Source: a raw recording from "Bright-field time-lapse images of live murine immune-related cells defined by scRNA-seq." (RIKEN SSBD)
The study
The depositors filmed single live mouse cells, then isolated each with an automated cell picker and assigned its type by single-cell RNA sequencing. One set covers three cell lines (T cell, leukemia, hematopoietic progenitor), apparently imaged as a mixture (inferred from the file name); the other covers primary blood CD4+ T, CD8+ T and B cells.

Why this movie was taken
It is one of many recordings collected to pair live-cell images with a sequencing-defined type; it was not chosen for a particular event. This cell was typed as the leukemia line. No treatment, stimulus or control is recorded; medium, temperature and substrate are unknown. Imaging is greyscale bright field, 20x objective, one focal plane; brightness is optical contrast that depends on focus, not a reporter. There are 30 frames, 1 min apart, 0 to 29 min. The field is a 32 x 32 µm crop, enlarged 4x (0.08 µm per pixel as shown; original 0.32 µm), with fixed contrast. The crop appears re-centred on the cell in each frame (inferred), so travel across the dish cannot be measured. Any other cell in view is of unknown type.

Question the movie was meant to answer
None specific to this cell is stated; what can be seen of its outline, shape and internal texture over 29 min, and does any of it change?

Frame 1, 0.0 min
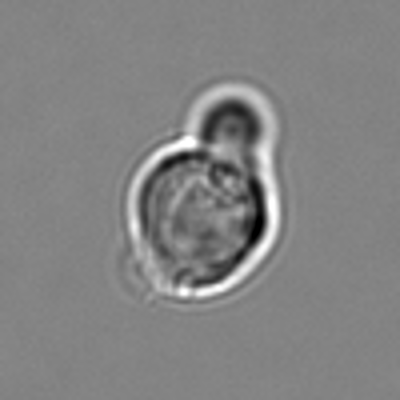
This is a single mouse leukemia cell, a blood-lineage cell that normally lives in suspension or only loosely attached. A contractile actin–myosin cortex beneath the plasma membrane holds such cells rounded. Where the cortex weakens or detaches, cytoplasmic pressure can push out a bleb; where actin polymerises, the cell extends a thin protrusion. No stimulus is recorded, so the movie samples spontaneous behaviour: whether the outline, shape and interior change over 29 minutes.

The cell is already asymmetric. Its body, about 11 µm across, carries a rounded knob several micrometres wide at one end. The body's outline runs into the knob along one side without a break, which favours an outgrowth of the same cell, either a large bleb or a uropod-like tail. A small neighbour or cell fragment stuck to the surface is not excluded. The knob looks smoother than the body, perhaps because it holds few organelles or lies at another focal height.

At roughly the opposite end, the edge is less sharp and a faint flap extends beyond it, possibly a thin protrusion. Together these hint at a front–rear axis, but one frame cannot show movement. A curved line inside probably marks part of the nuclear envelope, and small structures near the knob's base are probably vesicles or other organelles. The sharp, continuous border elsewhere suggests an intact membrane.

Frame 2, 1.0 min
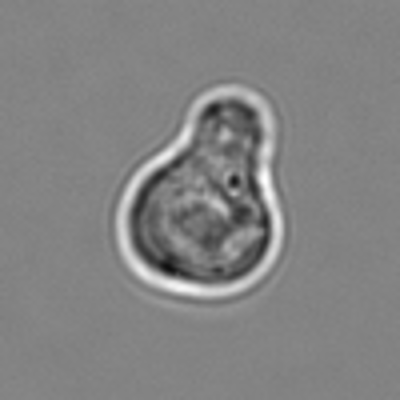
The cell has moved about 5 µm away from its knob, which now trails behind it and looks like part of this cell, not an attached neighbour. Measured against the faint fixed background, body and knob tip shift together by nearly the same distance, and the whole cell keeps its length of about 17–18 µm. It has become pear-shaped: the cleft at the knob's base has opened into a smooth slope, and the border runs from body to knob on both sides.

Mottled texture like that of the body extends through the neck into the knob, so cytoplasm and perhaps small organelles are probably continuous between them. A trailing knob fits a uropod-like rear, where actomyosin contraction would draw contents forward; a rotating cell or focus shift may account for some of the new texture.

At the leading end the faint flap is gone and the edge is smooth. The body now covers the place the flap occupied, so it was probably a thin leading protrusion that cytoplasm has filled, not one that was withdrawn. A compact, dark granule or vesicle now stands out below the neck, while the curved, probably nuclear, boundary looks rearranged. The intact border gives no sign of rupture.

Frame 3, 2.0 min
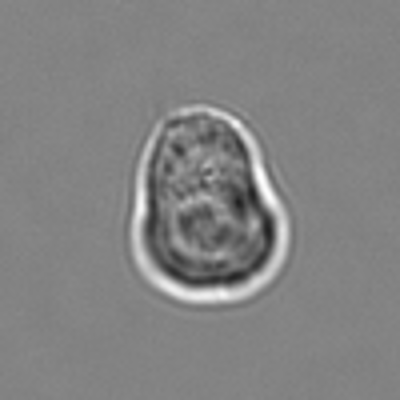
The cell is drawing its trailing knob into the body, and the former knob has become a broad lobe nearly as wide as the body. Over this minute the lobe widens from about 7 to 9 µm and the whole cell shortens by about 2 µm, while the body narrows a little. The lobe's tip moves nearly 5 µm, while the body's far edge hardly advances. Cytoplasm has therefore probably spread through a widening neck as the neck relaxed, the rear contracted, or both. Shallow shoulders still mark the old boundary.

Granular organelles now fill the lobe, while a rounded, probably nuclear, region stays in the body. This weakens the idea of an organelle-poor bleb, and a narrow uropod-like tail has not lasted. The lobe's fainter rim suggests a thinner edge, though focus or tilt could contribute. It is unlikely to be an advancing front: the cell shifts about 3 µm sideways during the minute, not toward the lobe.

The compact granule is no longer distinct, having probably moved or left focus. The border remains continuous, consistent with an intact membrane.

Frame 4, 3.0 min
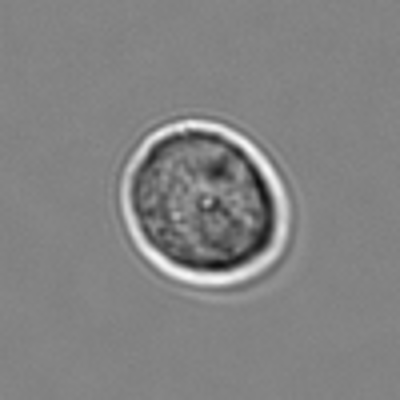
The cell has rounded up, merging lobe and body into a single compact, slightly oval shape. In one minute it has shortened from roughly 15 to 14 µm and both shoulders have gone, while its projected area has fallen by less than a tenth, so the contents have probably been redistributed and not lost. The lobe's end is drawn in by about 1.5 µm and the opposite edge hardly moves, so the lobe was pulled into the body and the body did not flow into it. The simplest explanation is that cortical actomyosin tension has evened out around the cell and drawn it toward a sphere. An elongated cell tipping on end could contribute, but would be expected to shrink more in projected area.

The lobe's formerly faint rim is now about as strong as the rest, which fits a thicker, rounder edge. A small notch and a flattened stretch of border show that rounding is incomplete.

The cell shifts only about 2 µm, less than in either of the two previous minutes. The probable nuclear outline is no longer distinct, and a refractile granule or vesicle sits near the centre; organelle movement, rotation or a focus change could each explain this.

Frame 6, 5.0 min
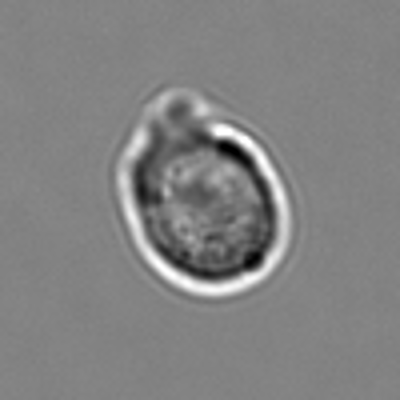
The cell does not hold its rounded state. It becomes nearly circular by 4 min, then within the next minute shifts nearly 4 µm to one side and pushes out a new protrusion about 5 µm wide and 3 µm long toward that side of its border. Its trailing flank draws in by about as much as its leading flank advances, so the body itself has moved. The smooth base and lack of granular organelles in the protrusion favour a bleb, in which cytoplasmic pressure inflates membrane where the cortex has weakened or detached. Actin polymerisation could also push out a lobe this quickly, and the protrusion's faint, uneven rim and web-like flank leave that open. A small round feature inside it may be a vesicle or a membrane fold.

The main border opens into the protrusion on both sides, so it is probably part of the cell. It arises near the 3 min notch, possibly a weak cortical site, although rotation could have broken that correspondence. A curved boundary, perhaps nuclear, lies behind its base.

A compact dark granule appears at the opposite margin by 4 min and a dark spot persists there, possibly the earlier central granule. Rounding was therefore a brief phase of repeated shape change.

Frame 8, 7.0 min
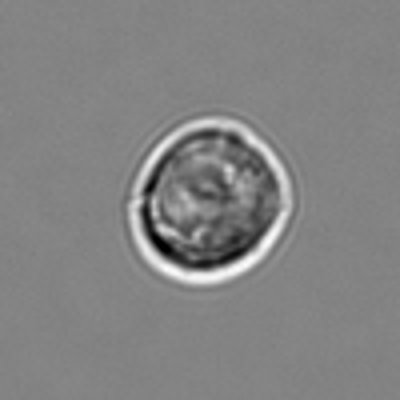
The cell fills its 5 min protrusion, then rounds up again. By 6 min a smooth, continuous border closes over the site and the cell is a blunt oval about 15 µm long. The body has moved about 2 µm toward the protrusion, and its new border lies at or slightly beyond the protrusion's former tip, while the opposite end has drawn in by about 1 µm. The cell therefore advanced into its protrusion and did not simply pull it back. Blebs elsewhere usually retract over 1–2 min as actomyosin rebuilds beneath the membrane (PMC4632591), but in migrating cells a bleb can be stabilised and serve forward movement (PMC3989058); an actin-driven lobe could be filled in the same way.

By 7 min this end has drawn back by about 2 µm and the cell is nearly as long as it is wide, about 13 µm. Its projected area falls by about 13%, consistent with a rounder, taller cell, so the small advance was not kept.

Cortical tension is probably still uneven. By 7 min a small step interrupts the border on one flank, with a blunt corner opposite and a shallow dent between them; either may be a weak constriction, a new lobe or a tilted view. A curved boundary near the stepped flank may be the nuclear envelope. The marginal dark spot is no longer distinct.

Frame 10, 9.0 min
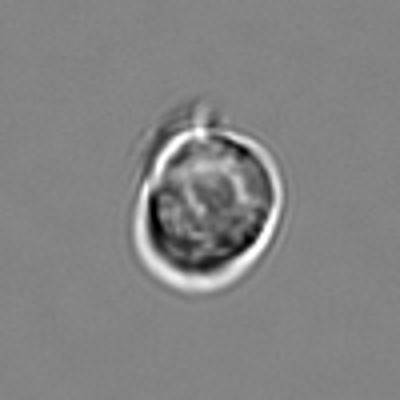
The cell is again extending a thin protrusion, and this one looks more like an actin-driven sheet or ruffle than a bleb. At 8 min a faint flap emerges near the shallow dent, and a straight streak runs inward from its base across several micrometres of the cell. By 9 min the streak has gone, leaving a short rib about 2 µm long and a filmy veil along the adjoining flank, ending at a step in the border. The streak and rib may be one membrane fold, first lying over the body and then seen edge-on, though a surface furrow or rotation is possible. The veil's low contrast and lack of granules suggest little cytoplasm inside; an out-of-focus bleb remains an alternative. This makes a ruffle more plausible for the web-like 5 min protrusion too.

The 7 min step did not become a lasting constriction: that flank was smooth at 8 min. The main body narrows slightly to about 12 µm. A rounded region about 4 µm across, bordered by curved lines, persists inside and may be a nuclear lobe or fold.

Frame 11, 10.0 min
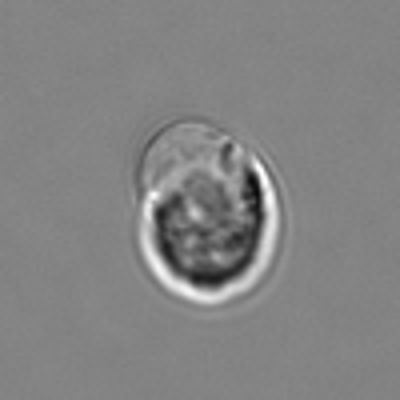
The cell has expanded the thin veil of 9 min into a broad, rounded lobe about 8 µm wide and 4 µm long. One edge of its base lies near the earlier step in the border, and the strong border that closed off the body beneath the veil is now open across most of the base, so cytoplasm has probably entered.

The smooth arc and sparse granules fit a pressure-driven bleb, which weakens the 9 min preference for a simple actin ruffle. The lobe's low contrast and thin rim also fit a flattened, actin-supported lamella, and a bleb growing beside a ruffle is possible. A dark, slit-like feature near the other edge of the base may be the remains of the fold, or a vacuole.

Organelles stay mostly in the body, which has narrowed to about 11 µm, and the rounded, possibly nuclear region lies just behind the lobe. Shallow dents at the opposite end hint at uneven contraction there. The cell looks polarised, yet its body shifts only about 1 µm in this minute, mostly sideways, so the lobe has not yet been followed by the rest of the cell.

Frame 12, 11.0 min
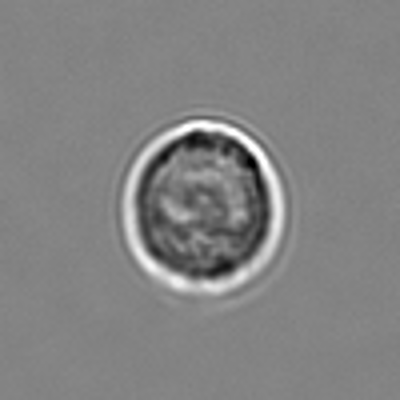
The cell has absorbed the broad lobe into a single, nearly round outline within a minute, while its body widens from about 11 to 13 µm. Its projected area does not fall, so cytoplasm was probably redistributed within the cell, not lost. The lobe's edge drew back by only about 1–1.5 µm of its 4 µm length, and the opposite end of the body moved outward by a similar distance, leaving the whole cell little shorter. The lobe was therefore partly withdrawn, probably as cortical actomyosin rebuilt beneath its membrane, and partly filled by cytoplasm spreading from the narrowed body. The cell as a whole did not advance toward it. Either a bleb or a lamella could end this way.

The former lobe side now has a strong, continuous border, consistent with a thicker, rounder edge, and the slit-like feature is no longer distinct. The polarised shape of 10 min was therefore transient and produced no net step in its direction. Shallow dents persist at the opposite end, so tension there may still be uneven. Curved lines around the centre may be a folded or lobed nucleus, although rotation or focus could have rearranged the view.

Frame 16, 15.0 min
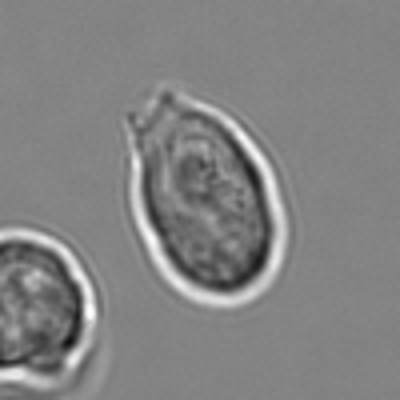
The cell moves first one way and then back, forming a new front on roughly the opposite side. At 12 min a smooth, low-contrast lobe breaks through the border on one flank, and the body follows it, shifting about 5 µm that way between 11 and 13 min. By 13 min the main border has reached the lobe's far edge and only a blunt corner remains, so the lobe, probably a bleb, was filled as the cell advanced.

At 14 min the cell pauses and a small, folded gap opens on the far side. Within the next minute that end becomes a drawn-out tip with two pointed corners joined by a concave, filmy edge. The tip advances by more than 5 µm and the blunt end follows by about 2.5 µm, so this is a leading end; retraction fibres at a rear are unlikely. Pointed corners suggest membrane stretched between actin ribs, favouring a ruffle over a bleb. The cell lengthens from about 14 to 18 µm and narrows to about 11 µm, probably through contraction along its sides. Small granules sharpen, perhaps because the cell has flattened.

A neighbour passes at roughly 10 µm per minute. Most of that movement is the neighbour's own: from 14 to 15 min it travels about 9 µm while this cell moves about 3.5 µm.

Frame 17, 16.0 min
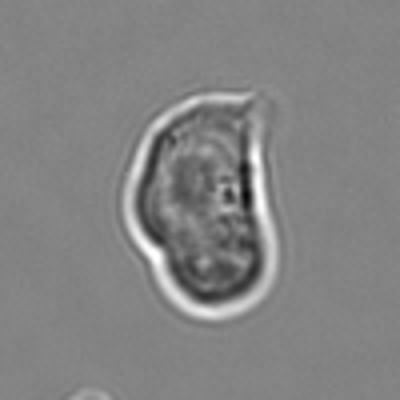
The cell keeps its new axis but remodels the protruding end. The two-cornered, filmy tip has been replaced by a smooth, blunt cap, while a single pointed corner with a faint flap now sits at the other side of that end. The front edge has advanced by only about 1 µm more and the rear by about the same, so cytoplasm has probably filled the earlier gap while actin-driven ruffling shifted sideways, although rotation could bring a different edge into view.

The cell is also bending or becoming waisted. A slight kink in one flank at 15 min has deepened into a notch, and the opposite flank has become gently concave, leaving a rounded rear lobe about 9 µm wide behind a front about 10.5 µm wide. The cell is no narrower at the notch than at the rear lobe, which suits bending or a bulging front better than a pinching ring; local contraction or uneven adhesion could still contribute. Granules gather along the concave flank, one now prominent, perhaps partly through focus.

The neighbour has receded rearward by about 14 µm relative to this cell. Nearly all of that is the neighbour's own travel, since this cell shifts only about 1–2 µm toward the ruffled end.

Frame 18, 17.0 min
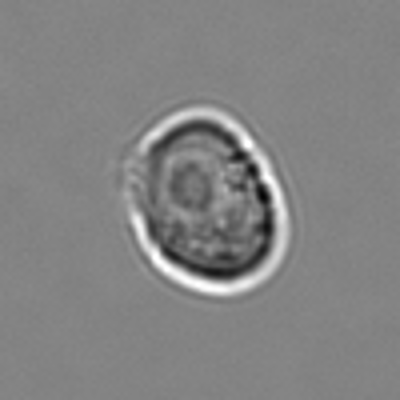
The cell gives up its elongated form and draws into a compact oval within a minute. It shortens from about 18 to 15 µm, the notch and rear lobe merge into a smooth border, and the former ruffled corner closes. The front edge withdraws by about 2.5–3 µm while the rear hardly moves, so the advance of the last two minutes is partly undone. Projected area falls by about 14%, which fits a rounder, taller cell under more even cortical tension, with no sign of rupture.

A patch about 4 µm long on the flank opposite the old ruffled corner now has a faint, finely wrinkled edge. It may be a new actin ruffle, which would mean protrusive activity has moved again, or the old one brought round by rotation.

Along the other flank, the dark band has become a row of separate spots, either granules or membrane folds gathered as the cell shortened. The rounded inner region, about 3.5 µm across, is sharper and ringed by curved lines; it could be a large nucleolus within the nucleus instead of the nuclear lobe suggested earlier.

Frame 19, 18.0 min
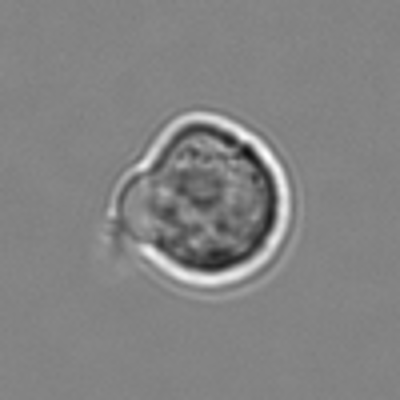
The cell pushes out a new lobe, about 6 µm wide at its base and 3 µm long, on the flank where the wrinkled patch appeared at 17 min. The lobe has a smooth arc and an almost granule-free interior that opens into the body, which favours a pressure-driven bleb. A faint, folded flap remains at one corner of it, probably the earlier ruffle displaced sideways. A veil also preceded a rounded lobe at 9–10 min, so in this cell ruffling and blebbing may share a site, perhaps where the cortex is being remodelled. An actin-driven lobe remains possible.

The body meanwhile becomes rounder, shortening to about 13–14 µm, consistent with cortical contraction forcing fluid into the lobe. The heavy dark spots along the far flank are reduced to two short stretches, but a row of fine specks persists just beneath that border. Small organelles therefore probably account for at least part of the earlier row, with membrane folds or edge shading adding to it. The rounded inner region persists, less sharply, so it is probably a stable nuclear structure.

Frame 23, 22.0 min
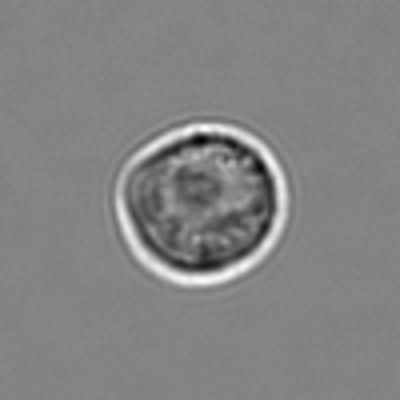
The cell enters its calmest phase so far, holding a compact form for about three minutes before a new asymmetry begins, and staying within about 1.5 µm of one place. It withdraws the 18 min lobe within a minute while the opposite border does not move, so the lobe was truly pulled back and not filled by the body. This fits a bleb, which elsewhere retracts over 1–2 min as actomyosin rebuilds beneath its membrane (PMC4632591). At 20 min the opposite flank briefly forms a blurred corner, perhaps a small ruffle, but by 21 min the cell is nearly circular, about 13 µm across. Cortical tension is then probably close to even.

By 22 min a blunt corner with a thinner rim bulges on roughly the flank that carried the 18 min lobe. Curved lines parallel to its edge enclose a nearly granule-free crescent. It could be a new bleb lifting away from the old cortex, or a shallow lamella; recurrence here hints at a weak cortical site.

The rounded inner region keeps roughly the same place despite fading at 20–21 min, supporting a stable nuclear structure and arguing against a large rotation. Small dark granules stay near the far flank, as expected of organelles there.

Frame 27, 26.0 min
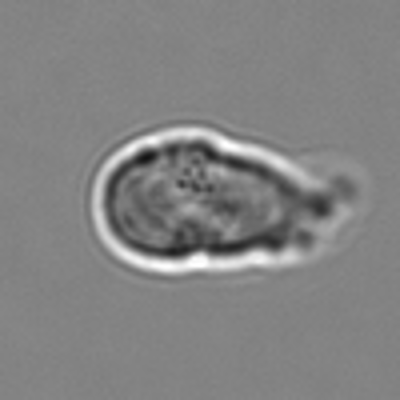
The cell leaves its calm phase and switches from rounded blebbing to an elongated, ruffling state that carries it forward. The 22 min corner is gone by 23 min, and by 24 min a smooth, tapering lobe extends about a quarter of the way round the border. Its thin rim, granule-free interior and withdrawal within a minute, while the body stays in place, fit a bleb. The new position weakens the suggestion of one recurring weak cortical site.

By 25 min another side, about a third of the way round from that lobe, carries a faint flap and a finger about 4 µm long, joined by a taut edge. Their shapes favour actin-supported ruffles. A minute later the body has stretched from about 12 to 17 µm, with a filmy, folded tip beyond, much as at 14–15 min. The cell's centre moves about 5 µm toward that end and its rounded end follows by about 2.5 µm, so the ruffled end is a front, not a trailing tail. Cytoplasm has probably been squeezed toward it, and slight mid-body indentations suggest contraction there.

A cluster of discrete granules shifts from the margin inward, confirming organelles there. The rounded nuclear structure, clear at 24 min, is no longer distinct, perhaps through rotation or nuclear deformation.

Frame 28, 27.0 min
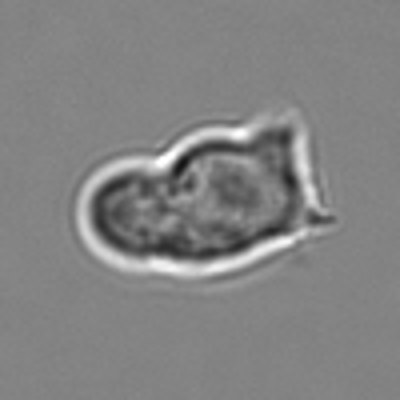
The cell goes further into its elongated state, sharpening the step between a narrow rear and a spreading ruffled end. The slight indentation on one flank is now a sharp notch, and the blunt rear behind it has narrowed from about 10.5 to 8.5 µm while the other end stays broad. The cell's centre moves another 2–3 µm toward the ruffles and the rear follows by about 1.5 µm, so forward movement continues, more slowly. Actomyosin contraction at the rear is probably squeezing contents toward the ruffles. The cell is no narrower at the notch than in the rear itself, so this is a shoulder between rear and front and gives no clear sign of a pinching ring; bending could contribute.

The filmy, folded tip has become two corners, one drawn into a spike about 2 µm long, joined by a taut edge about 9 µm wide. As at 15 min, this fits membrane stretched between actin-supported points; adhesion at the corners is possible.

A rounded region with a darker centre now fills the broad end, with granules near the notch behind it. It may be the nucleus moved forward, though rotation or focus could reveal it. The border stays continuous, and a notch alone is not evidence of division.

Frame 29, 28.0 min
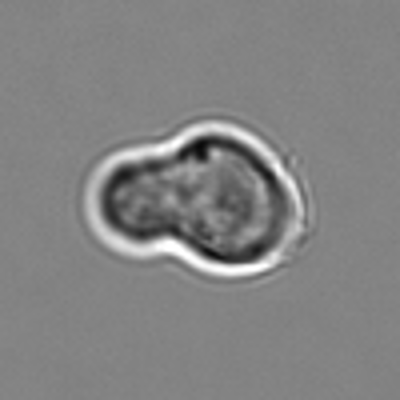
The cell has pulled back its two-cornered ruffle and now ends in a smooth, rounded cap, while its notch softens and both flanks become concave. The spike and taut edge are gone, leaving thin flaps along a faint front rim. The front withdraws by about 2.5–3 µm and projected area falls by about 15%, while the rear stays within a fraction of a micrometre of its place. This differs from 15–16 min, when the front kept its ground as the gap filled; here retraction dominates, although one flank of the broad end bulges outward by 1–2 µm and must have received cytoplasm.

The rear forms a nearly parallel-sided lobe about 8 µm wide that steps out to a front about 11 µm wide. It is hardly narrower at the step than along the rear lobe, so the shape fits a contracted, stiffer rear behind a wider front holding the nucleus. A contractile ring at the step is possible but not shown. The step stays about 7 µm from the blunt tip.

The rounded region persists in the broad end, behind a granule-poor crescent, supporting a nucleus ahead of the step. A compact dark granule now lies against the flank just ahead of the old notch, probably one of the granules seen there before.

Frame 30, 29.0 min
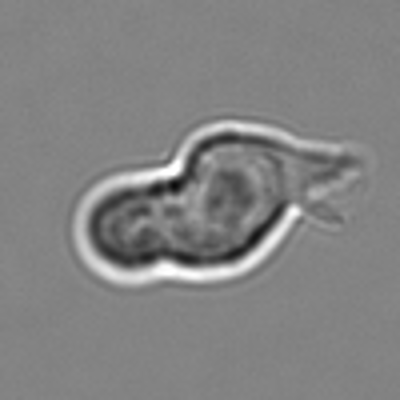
The cell drives its ruffled end out again, replacing the smooth 28 min cap with a forked extension about 6 µm long. The whole cell stretches from about 18 to 23 µm, its longest so far. The front gains nearly 5 µm while the rear stays put, so the cell lengthens without its rear following. One flank tapers into a pointed prong with a folded veil, and a thinner spike stands beside it. The low contrast and folded, pointed edges favour actin-supported membrane over a bleb.

The narrow rear stays about 8 µm wide, with a sharp shoulder where it meets the broad end. It has not moved detectably for two minutes and may be holding to the substrate. The dark granules now sit at or just behind the notch, and the rear lobe has not shrunk, so steady forward squeezing is not evident. A rounded region with a 4 µm dark centre sharpens ahead of it, supporting a nucleus with a prominent nucleolus there.

Over 29 minutes, the cell has alternated between compact, mostly blebbing phases and elongated, ruffling ones, without visible rupture or division. It has moved in short steps of up to about 5 µm per minute, repeatedly changing direction, and ends about 7 µm from its start. This fits a living, contractile cell that crawls without lasting direction.

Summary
This mouse leukemia cell appears to change shape and shift position through contractile actomyosin beneath its membrane, fluid pressure in its cytoplasm, and actin-driven extension of its edge. Neither actin nor myosin is labelled, so these mechanisms are inferred from shape and speed.

At 0–2 min the cell moved away from a trailing knob, which broadened and was drawn into the body; by 3–4 min the cell had rounded up. Smooth or low-contrast protrusions at 5, 10, 12, 18 and 24 min were each gone, or nearly so, a minute later. Most resemble blebs, though those at 5 and 10 min could also be ruffles or lamellae. They ended differently: the body moved into those of 5 and 12 min, those of 18 and 24 min were pulled back, and that of 10 min was partly withdrawn and partly filled.

The cell elongated at 14–16 min behind a pointed, filmy front, became compact by 17 min and was calmest at 19–22 min. From 25 min it elongated again, moved about 7 µm toward its ruffles in two minutes, and reached about 23 µm by 29 min with a narrow, stationary rear and a forked front. The border showed no visible rupture, and the cell did not divide.

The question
The movie answers the descriptive question clearly for outline and shape, but only partly for internal texture. The outline changed repeatedly: knobbed at 0 min, bearing a protrusion at 5 min, elongated with a two-cornered tip at 15 min, compact with a blunt corner at 22 min, and narrow-reared with a forked end at 29 min. Projected area was roughly 15–30% larger in the elongated phases than in the calm one. Granules and curved lines also changed in visibility and position, while a rounded, probably nuclear, region recurred at 15, 22 and 29 min. One focal plane cannot separate organelle movement from rotation or focus changes.

Although the view follows the cell, the faint background pattern is shared between frames and shows its travel: short steps of up to about 5 µm per minute, changing direction, ending about 7 µm from the start. This assumes the dish stayed still; when the cell was calm, apparent shifts were about 1 µm or less per minute. One cell cannot show whether this behaviour distinguishes the leukemia type, and other recordings of the same line range from a compact ruffling cell to a lastingly polarised crawler.

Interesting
1. The cell changed between compact, mostly blebbing phases and elongated, ruffling ones at about 14 and 25 min, and moved toward its ruffles each time. This could reflect a shifting balance between contractility and actin polymerisation; such switching is known in other cells (PMC3989058). I am confident of the shape changes and movement, less so of the mechanism. Filming labelled actin and membrane while inhibiting myosin II or Arp2/3 would test it.

2. Some protrusions were followed by the body and others were withdrawn. In two cases, 9–10 and 17–18 min, a veil or wrinkled patch came before a rounded lobe, and neither lobe led to an advance. Ruffling and blebbing may share sites of cortical remodelling, and a protrusion may lead to movement only if it is stabilised. Confidence is low, with few examples and possible rotation. Fast three-dimensional imaging of membrane, actin and ezrin could show which protrusions rebuild a cortex or attach.

3. From 27 to 29 min the rear stayed in place as a lobe about 8 µm wide while the front, with a probable nucleus in its broad base, withdrew and extended again. The rear could be adherent, or simply stiff and contracted; no pinching ring was evident. Confidence is high for the stationary rear, low for its cause. Labelled myosin and DNA with adhesion imaging would help.

